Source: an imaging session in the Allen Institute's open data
# Inhibitory cells in visual cortex echo each flash at rest and treat repetition differently at different depths

The same flash of stripes did two quite different things to the inhibitory neurons of this mouse's primary visual cortex. While the animal ran, the cells answered with one smooth swell. While it stood still, the deeper cells answered together in three beats, a quarter of a second apart, and the last beat came when the screen had long been blank.

The cells also differed with depth. Those just under the brain surface barely followed a repeating grating but responded strongly when it changed. About 200 µm down, one cell in five had another habit: its activity crept upward for tens of seconds while nothing changed. These cells climbed mainly under one of the two orientations shown, and fell back when it was replaced. All measurements below come from one hour in one mouse. Results from other work are cited, and guesses are marked.

## The cells and the task

Cortical inhibition comes from several families of neurons. Parvalbumin cells inhibit the bodies of excitatory cells, and somatostatin cells inhibit their dendrites. VIP cells mainly inhibit other inhibitory cells. Layer 1, at the surface, has its own inhibitory cells, which sit among axons arriving from distant parts of the brain. In this five-month-old male, the calcium indicator jGCaMP8s was targeted to all of these families. The recording therefore samples inhibition broadly, but cannot assign any cell to a family.

A two-photon microscope followed 527 cell bodies in eight planes, from 34 to 312 µm deep, about eleven times a second. The top two planes lie in presumed layer 1 and the rest mostly in layer 2/3. Activity is given as fluorescence above baseline (ΔF/F, in percent), and differences as percentage points. A flash response is the rise from just before the flash to 0.15–0.35 s after its onset.

The head-fixed mouse was at an early stage of training on change detection, before the stage that uses natural images. A stationary grating appeared for 0.25 s every 0.75 s. The four gratings formed two parallel pairs, 0°/180° and 90°/270°. After a median of 19 flashes the grating turned by a right angle, and a prompt lick earned water. Licking too early postponed the change. The mouse caught 133 of 167 scored changes, typically in 0.43 s, but also licked at 18% of repeats. It ran on its disc for a third of the hour. No pupil or eye record was available, so running is the main sign of arousal.

## 1. At rest, flashes make the inhibitory cells ring in three beats

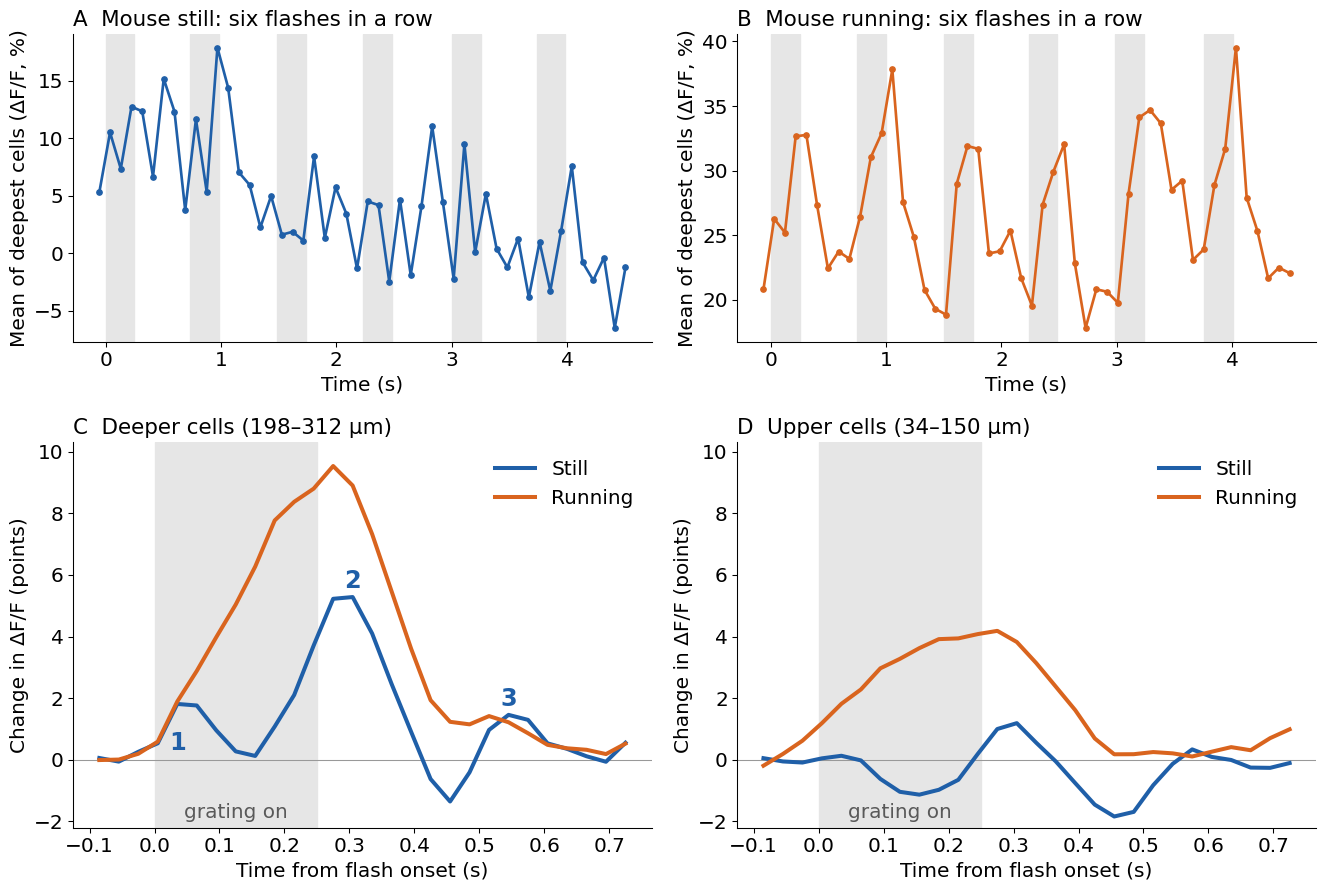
*A, a strong example of ringing; B, a running stretch. C and D, averages of 1,069 still and 620 running flashes without licking. Grey bands mark the grating.*

In the still mouse, cells below about 200 µm peaked at roughly 0.05, 0.29 and 0.54 s after flash onset, give or take a few hundredths of a second of clock offset. The first peak follows the grating's arrival. The second begins to build at about 0.16 s, too early to be simply a response to its removal. Nothing on the screen coincides with the third. It rose 2.4 points from the preceding trough at rest, and only 0.1 during running.

A 4 Hz component was locked to the flashes in 432 cells (82%). Any sharp response repeated at this pace would contain one, but 97% of these cells peaked within about 40 ms of a common phase. Its amplitude grew with depth, from 0.6 points in the top plane to 1.7 in the bottom one. Running cut the shared rhythm from 1.1 to 0.4, largely by scattering the cells' timing, since single cells lost only about a quarter of their amplitude. It was stronger at rest in 31 of the 33 grating sequences that contained both states.

The neuropil, the mesh of labelled fibres around the cells, rang too. Yet with its signal subtracted in full, 222 cells still rebounded at the third beat, against 50 that dipped. Movement is an unlikely source, because the beat persisted with the disc motionless and had the same sign in most cells. The rhythm was evoked: almost no 4 Hz peak remained beyond the part locked to the flashes. In about 19 s of rest before and after the task, with no flashes, fast neuropil fluctuations were little more than a third as large.

Familiar visual stimuli are known to evoke oscillations near 5 Hz in the voltage and firing of mouse visual cortical neurons (Gao, Lim and Chubykin, 2021). The beats here may be related. My guess is that the task feeds them: flash onset, flash offset and the next onset all fall on a 0.25 s grid, like well-timed pushes on a swing. That same coincidence prevents a firm conclusion. No flash was ever omitted, so a true oscillator cannot be told from a single rebound after each offset. Ringing was not stronger before missed changes than before detected ones.

## 2. Running recruits most cells, and a few wait for long rest

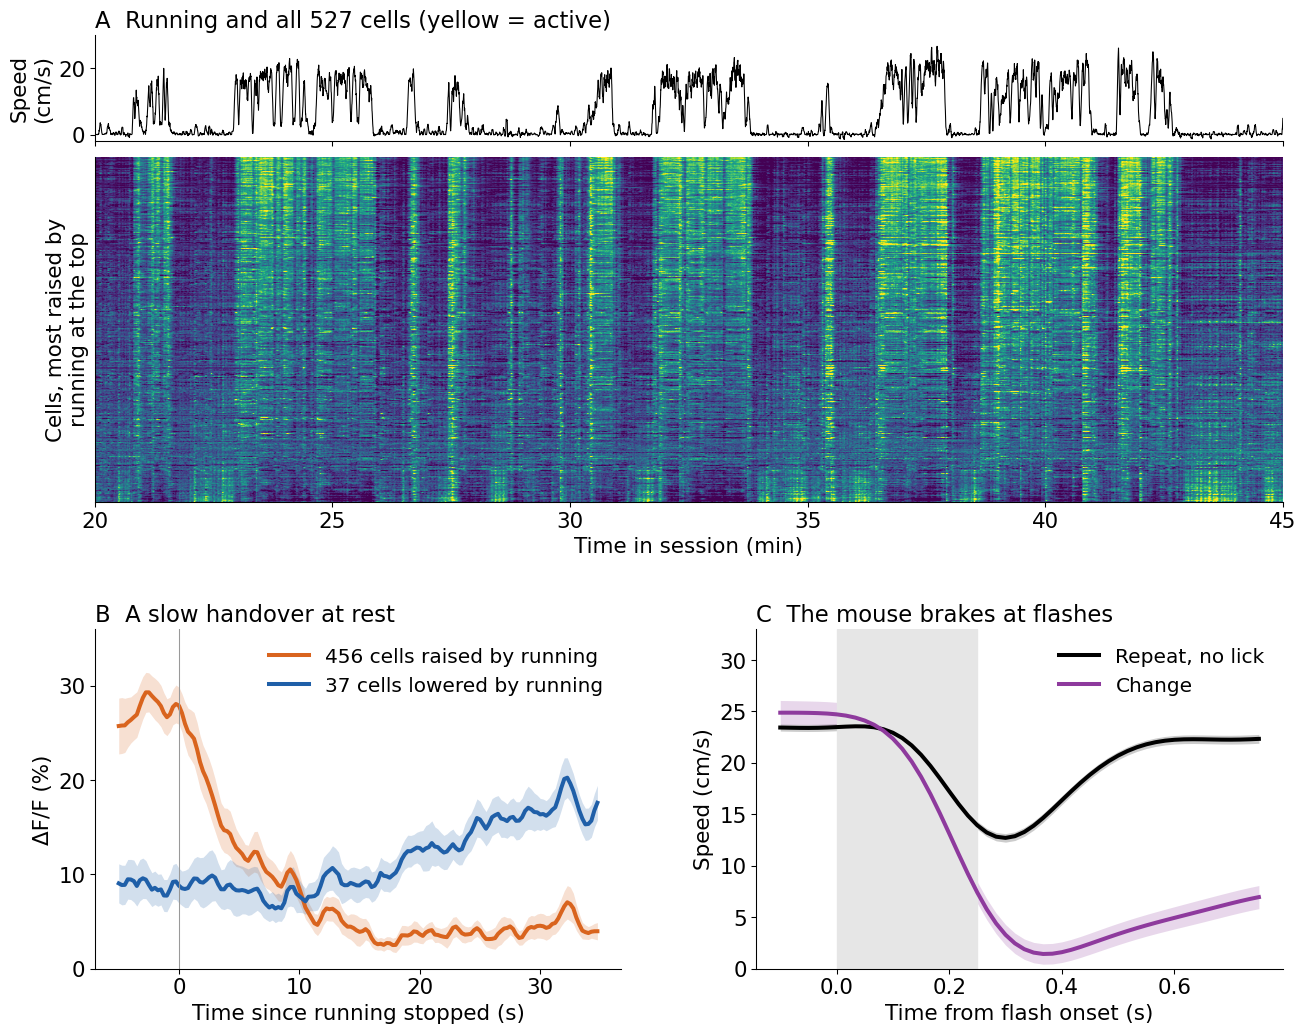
*A, 25 minutes of the session. B, the 21 stops followed by at least 35 s without sustained running. C, speed around flashes. Shading around curves is the standard error.*

Running raised activity in 456 cells (87%) and lifted the population mean from 7% to 30%. Of these cells, 95% brightened more than their surrounding neuropil.

Running also reshaped activity around each flash. At rest, flashes suppressed about a third of the 256 cells in the upper four planes and excited about one in seven. The deeper planes leaned the other way, with about half excited and a tenth suppressed. During running, 428 of all 527 cells rose with the flash and only about 30 fell. Between a fifth and a half of the cells suppressed at rest now rose, depending on how rest and baseline are defined. Nearly half of their rise came before the grating appeared, however, so it may reflect anticipation as much as a reversed visual response. VIP cells are known to ramp up before familiar images in this task (Garrett and colleagues, 2020).

Thirty-seven cells were less active during running, 21 of them even before their neuropil was subtracted. Thirty of the 37 lay in the upper four planes. They did not simply switch on when the legs stopped. They stayed low for about 15 s while the majority faded, then climbed from 8% to 17% by half a minute. The late rise appeared after 17 of 21 stops and was absent from their neuropil.

Running is known to increase activity in VIP, somatostatin and parvalbumin cells alike during visual stimulation (Pakan and colleagues, 2016). The broad rise here agrees, and probably reflects neuromodulation together with stronger local excitation. The late-rising minority seems to follow something slower than movement. I would guess that these cells are held down by arousal, or by the inhibitory cells it recruits, and are released as it ebbs.

## 3. The flashes pace the legs, but braking does not explain the cells

The running mouse braked even at repeats that it did not lick for. Across 560 such flashes, speed fell from 23.5 to 12.7 cm/s at 0.30 s and had nearly recovered by the next flash. It dropped by more than a fifth after 76% of these flashes, against 37% of randomly chosen moments. After a real change the mouse almost stopped, at 1.4 cm/s. It may begin preparing a response to every flash and usually abandon it.

This rhythm of the legs could have masqueraded as a visual response, but it did not. Layer 1 cells rose by 3.3 points on the quarter of flashes with the least braking and by 3.5 on the quarter with the most. Deeper cells responded slightly less when braking was hard. The large flash response during running is therefore more likely visual drive amplified by the running state, perhaps with anticipation added near the surface.

## 4. Layer 1 responds mainly when the grating changes

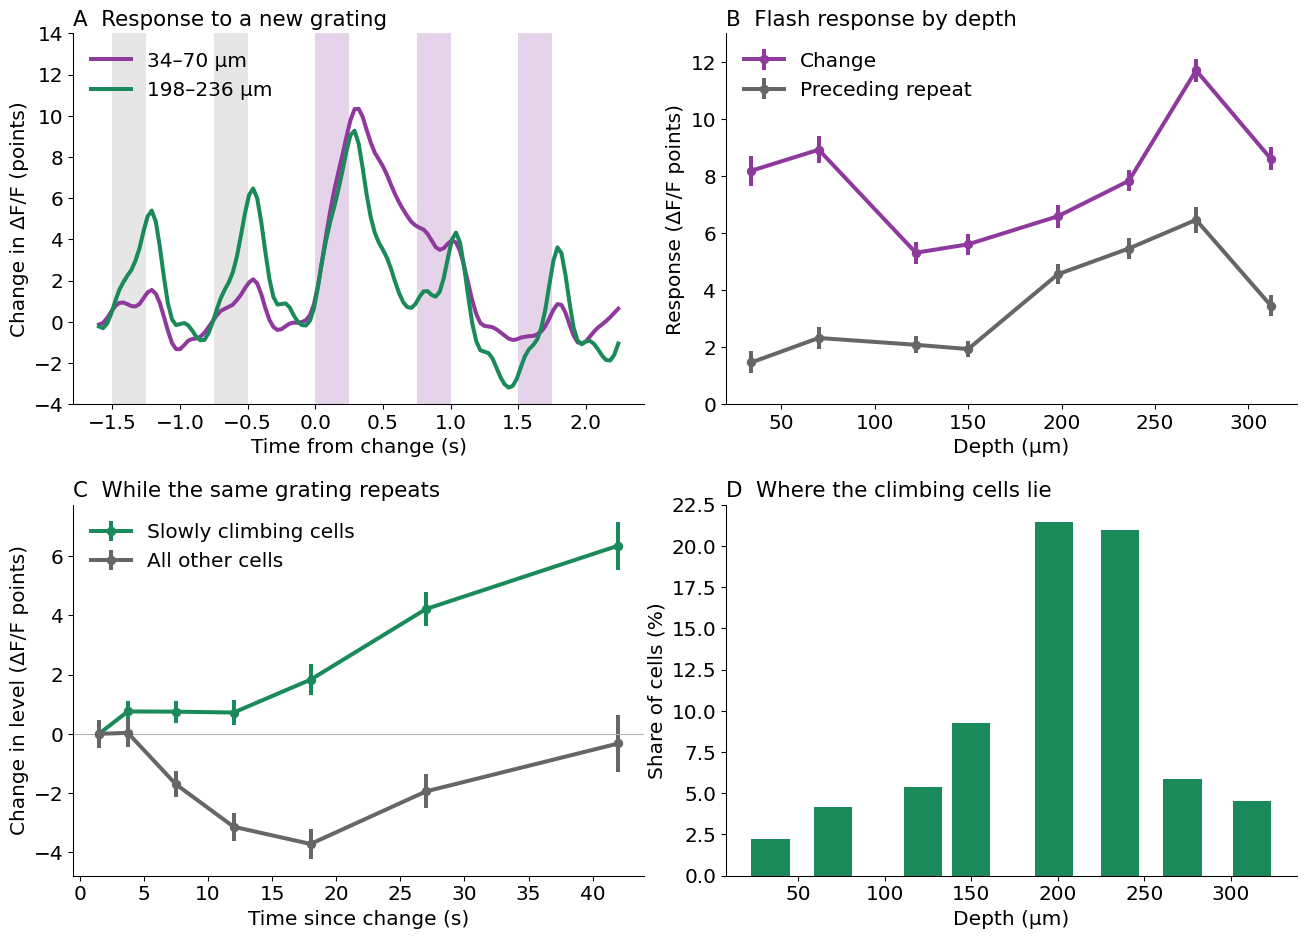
*A and B, averages over 172 changes; purple bands mark the new grating. C, activity under both orientations with running and licking allowed for, measured on sequences not used to pick the cells. Bars are standard errors.*

A new grating drew a larger response than the preceding repeat in 257 cells (49%), and a smaller one in 33. The contrast was sharpest at the surface. Layer 1 cells gave 2.0 points to a repeat and 8.6 to a change, a ratio of 4.3 (95% interval 3.2–6.8). Cells at 198–236 µm gave 5.1 and 7.3, a ratio of only 1.4. The ratio was about 2.5 at 122–150 µm and 2.0 in the two deepest planes. When the mouse was still, layer 1 gave just 0.4 points to a repeat and 6.9 to a change.

This response did not need a lick or a reward. It was present within 0.15 s, well before the typical lick. It reached 7.2 points on changes the mouse missed, but only 2.4 on repeats at which the mouse licked by mistake. It also grew with the wait, by about one point for each doubling of the preceding sequence.

Layer 1 stands out chiefly for how little it does on repeats, since the deepest cells responded to changes at least as strongly. Slow calcium decay could also flatten its response to rapid repeats. The simplest mechanism is that its inputs adapt to the repeated orientation and a new orientation finds fresh ones. A true surprise signal from higher areas would look the same in this task. Some layer 1 cells are known to give prolonged inhibition to the distal dendrites of excitatory neurons (Abs and colleagues, 2018, in auditory cortex). If these do likewise, those dendrites receive a burst of inhibition just when the scene changes.

## 5. Some cells near 200 µm climb while one orientation repeats

At least fifty cells grew steadily more active as the same grating repeated, and only a handful steadily declined. Records shifted in time produced at most two such climbers. The fifty were concentrated in a band, making up 21% of cells at 198–236 µm and 5% elsewhere.

On sequences not used to pick them, the climbers rose from 8.7% just after a change to 15.0% about 40 s later, with most of the rise after 12 s. The other cells sagged by nearly four points over the first 18 s and then returned to where they began. Part of the late rise is thus shared, but only the climbers ended above their starting level. What grew was mainly their sustained level. Their response to each flash recovered within about 10 s and then changed little.

The climb persisted in the still mouse, and 43 of the 50 cells kept it when the preceding 48 s of running were allowed for. Only three were among the cells that wait for long rest. It did depend on the grating: the climbers gained about ten points under 0°/180° but only three under 90°/270°.

Their fall after a change was even more lopsided. Beyond what the population's shared fluctuations predict, they dropped nine points within seconds when a long sequence of 0°/180° ended, and not at all when one of 90°/270° ended. Much of the fall is therefore the loss of a favoured grating rather than a general reset. Mistaken licks left them high, and their level tracked time since the change better than time since water, although the two mostly ran together. After the 14 misses that followed long sequences, they fell only relative to the other cells.

Both somatostatin and parvalbumin cells are candidates. Somatostatin cells become more active as gratings grow familiar over days (Hayden and colleagues, 2021). On the other hand, over seconds of sustained stimulation parvalbumin and VIP cells tend to build up, while most somatostatin cells fade (Heintz and colleagues, 2022). My guess is that the climbers supply an accumulating inhibition that helps to discount a persisting orientation.

## 6. Orientation preference reverses in the same band

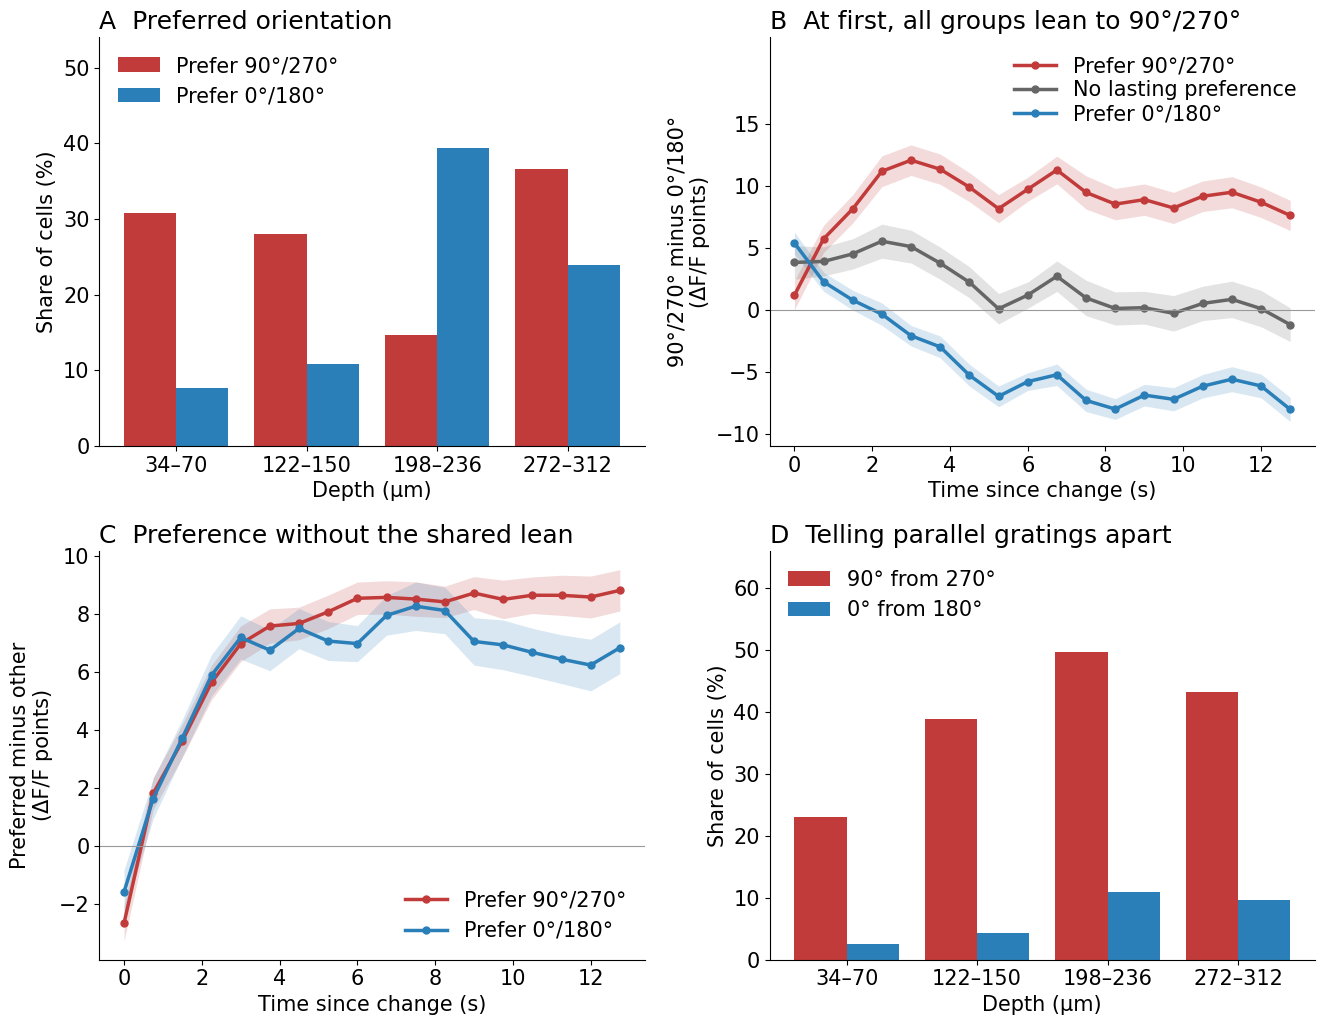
*A and D, shares of cells with a significant difference. B and C, measured on sequences not used to pick the cells; in C the grey curve of B has been subtracted. Shading is the standard error.*

By the usual convention 0°/180° is vertical and 90°/270° horizontal, although the images were not available to confirm it. Nearly half the cells (254) preferred one pair, by a median of six points. Preferences held between the two halves of the session (correlation 0.88), and the population identified the orientation of held-out repeats almost without error.

The favoured orientation depended on depth. In the upper four planes, 75 cells preferred 90°/270° and 24 preferred 0°/180°. At 198–236 µm the balance reversed, to 20 against 54. In the two deepest planes it swung back, to 49 against 32.

Just after a change, the whole population leaned towards 90°/270°. Changes to that pair drew about ten points, against six for the other. Even cells with no lasting preference stayed four to five points higher for about 4 s. This shared lean briefly masked the preference of the 0°/180° cells, which took about 4 s to reach half its final size, against under a second in the other camp. With the lean removed, the two camps followed the same course and reached halfway in about 1.5 s. Lingering calcium contributes to that remaining lag.

More than half of the climbers preferred 0°/180°, and few preferred the other pair. A reversed orientation bias, little contrast between change and repeat, and slow build-up thus meet at one depth. My guess is that different inhibitory families with different inputs dominate at different depths. Shared biases have a precedent: VIP cells as a group favour one direction of motion (Millman and colleagues, 2020). One column of tissue cannot show whether this layering is general.

## 7. Many cells separate two gratings of the same orientation

Turning a stationary grating through 180° leaves its orientation unchanged, and can only shift where the light and dark bars fall. The task never asked the mouse to tell such twins apart. Even so, 207 cells (39%) distinguished 90° from 270°. Only 37 (7%) clearly distinguished 0° from 180°, although the two comparisons rested on almost equal numbers of sequences, 87 and 86. The population told the first pair apart on 99.8% of held-out flashes, and the second on 84%.

Of the 207 cells, 119 favoured 90° and 88 favoured 270°. A common shift in arousal would not split them this way, and the neuropil, where it clearly differed, favoured only 90°. These cells apparently do not pool their inputs widely enough to lose the position of the bars.

Why mainly one pair? Head-fixed mice move their eyes mostly horizontally (Meyer and colleagues, 2020). Such movements would slide vertical bars across a receptive field and blur their position, while leaving horizontal bars in place. That would produce this asymmetry, but it is a guess without an eye record. The place where the bar edges happened to fall on this patch of the visual map could do the same.

## 8. The cells kept signalling changes as the mouse let more pass

For the first 46 minutes, a boundary chosen by eye, the mouse caught 93% of changes and licked at 21% of repeats. In the remaining quarter of an hour these figures fell to 58% and 7%. The inhibitory cells did not follow. Their mean change response was 7.6 points before the decline and 8.3 during it. Their response to repeats during running was 5.1 and 5.5, and the ringing at rest was 1.1 in both periods. Their resting level did rise, from 5% to 10%, but that cannot be separated from slow baseline changes or from focus drift of up to 6 µm.

Detected changes drew somewhat larger responses than missed ones, 8.2 points against 6.6, and the gap was also present within the late period. It was not reliable once running, orientation and time were allowed for, although 34 misses cannot exclude a modest effect. My guess is that the late failures arose beyond this circuit, as thirst waned. To the end of the hour, these inhibitory cells went on signalling changes that the mouse increasingly let pass.

